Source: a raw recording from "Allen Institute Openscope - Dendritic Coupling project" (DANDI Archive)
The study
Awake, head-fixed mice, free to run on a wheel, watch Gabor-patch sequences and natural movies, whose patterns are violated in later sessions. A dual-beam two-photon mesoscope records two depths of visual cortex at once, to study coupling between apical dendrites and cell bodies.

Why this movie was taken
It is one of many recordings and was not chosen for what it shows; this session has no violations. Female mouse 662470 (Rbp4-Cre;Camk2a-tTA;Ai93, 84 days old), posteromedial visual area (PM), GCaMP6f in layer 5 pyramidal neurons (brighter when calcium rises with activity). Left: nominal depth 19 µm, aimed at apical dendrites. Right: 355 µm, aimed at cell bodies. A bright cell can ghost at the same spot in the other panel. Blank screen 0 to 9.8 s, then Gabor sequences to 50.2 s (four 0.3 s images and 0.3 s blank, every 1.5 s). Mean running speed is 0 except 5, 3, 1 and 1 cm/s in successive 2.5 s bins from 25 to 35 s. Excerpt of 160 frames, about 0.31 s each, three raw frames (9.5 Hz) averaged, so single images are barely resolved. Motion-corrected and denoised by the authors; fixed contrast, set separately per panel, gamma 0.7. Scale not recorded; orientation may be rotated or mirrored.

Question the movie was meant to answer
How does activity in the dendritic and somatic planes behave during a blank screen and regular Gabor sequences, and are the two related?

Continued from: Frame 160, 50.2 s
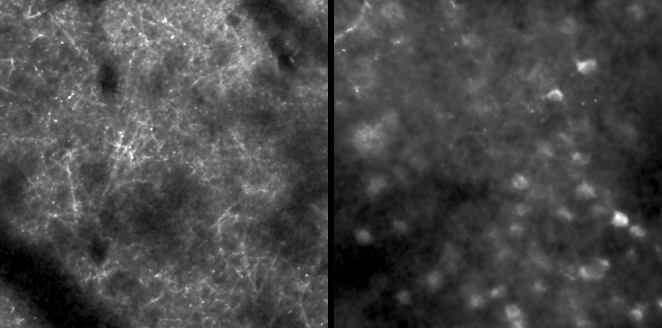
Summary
Layer 5 pyramidal neurons have deep cell bodies and apical tufts in layer 1. Back-propagating spikes can carry somatic activity upward, and dendritic calcium spikes can drive somatic bursts; GCaMP6f reports the calcium from either. Firing stayed sparse in both planes. Under the blank screen, individual somata fired at about 3, 4, 6 and 8 to 9 s, and layer 1 branches flared at 3.5, 6.0 and 6.9 s. Gabor sequences from 9.8 s recruited neither plane broadly, nor did running from 25 s; different cells and branches took turns. Many layer 1 episodes began with a somatic rise, at about 14, 16, 17, 18, 19.9, 21, 30.9, 36.9, 40.1 and 47 s. Two pairs repeated: one soma and a curved branch at 14.2 and 16.1 s, and a lower-edge soma with a long process and vessel-side branch at 19.9 and 30.9 s. A forked branch at 33.1 s and a soma at 24.6 s had no clear partner. Dendrites usually dimmed within a sample or two, whereas somata often drained over a second or more, as expected if thin processes clear calcium faster.

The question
Both planes stay sparse from blank screen to Gabor sequences, with no population-wide onset response and no consistent sequence phase, although the blank lasts under 10 s and weak responses could be missed. The planes are related: 11 of 20 layer 1 episodes began in the same 0.31 s sample as a somatic rise, against about 3 expected when one plane is shifted in time. That count leaves out signals at the same spot, so ghosting does not explain it, and two other sessions from this mouse show a similar excess between the planes. In other V1 layer 5 neurons, almost all tuft events are seen in the soma but many somatic events fade before the tuft, and neither visual stimulation nor running changes the coupling (PMC6974354). Somata without partners fit that asymmetry; branches without partners (33.1 s) may have somata outside the deep field. No tuft is traced to a soma, and the sampling hides which led, so back-propagation, dendritic spikes and shared input remain possible contributors.

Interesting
1. The lower-edge soma fired twice, and its candidate dendrites followed the same paths both times. At 30.9 s the dendritic rise was about twice that at 19.9 s and the soma stayed saturated longer, as if longer bursts invade the tuft more strongly. Confidence is fairly high that they share a cell, low about direction. Tracing the cell through a volume stack, with faster imaging, would test this.

2. The deep corner holds at least two sets of dendrites. One, with its spot, fires at 14.2, 19.9, 36.9, 38.5, 40.7, 44.8 and 50.2 s; the other only at 26.5 and 28.1 s, while the mouse ran. I am fairly confident they differ, unsure whether they are two cells or branches of one, and two events cannot link the second set to running. A volume stack and more running bouts would decide.

3. The diffuse background rises and falls together at both depths, for example at 3.2 s, when somatic firing is sparse. It could be neuropil calcium from shared input, or a change in excitation or focus. Confidence in the shared fluctuation is high, in its cause low; imaging a calcium-insensitive label alongside would separate these.

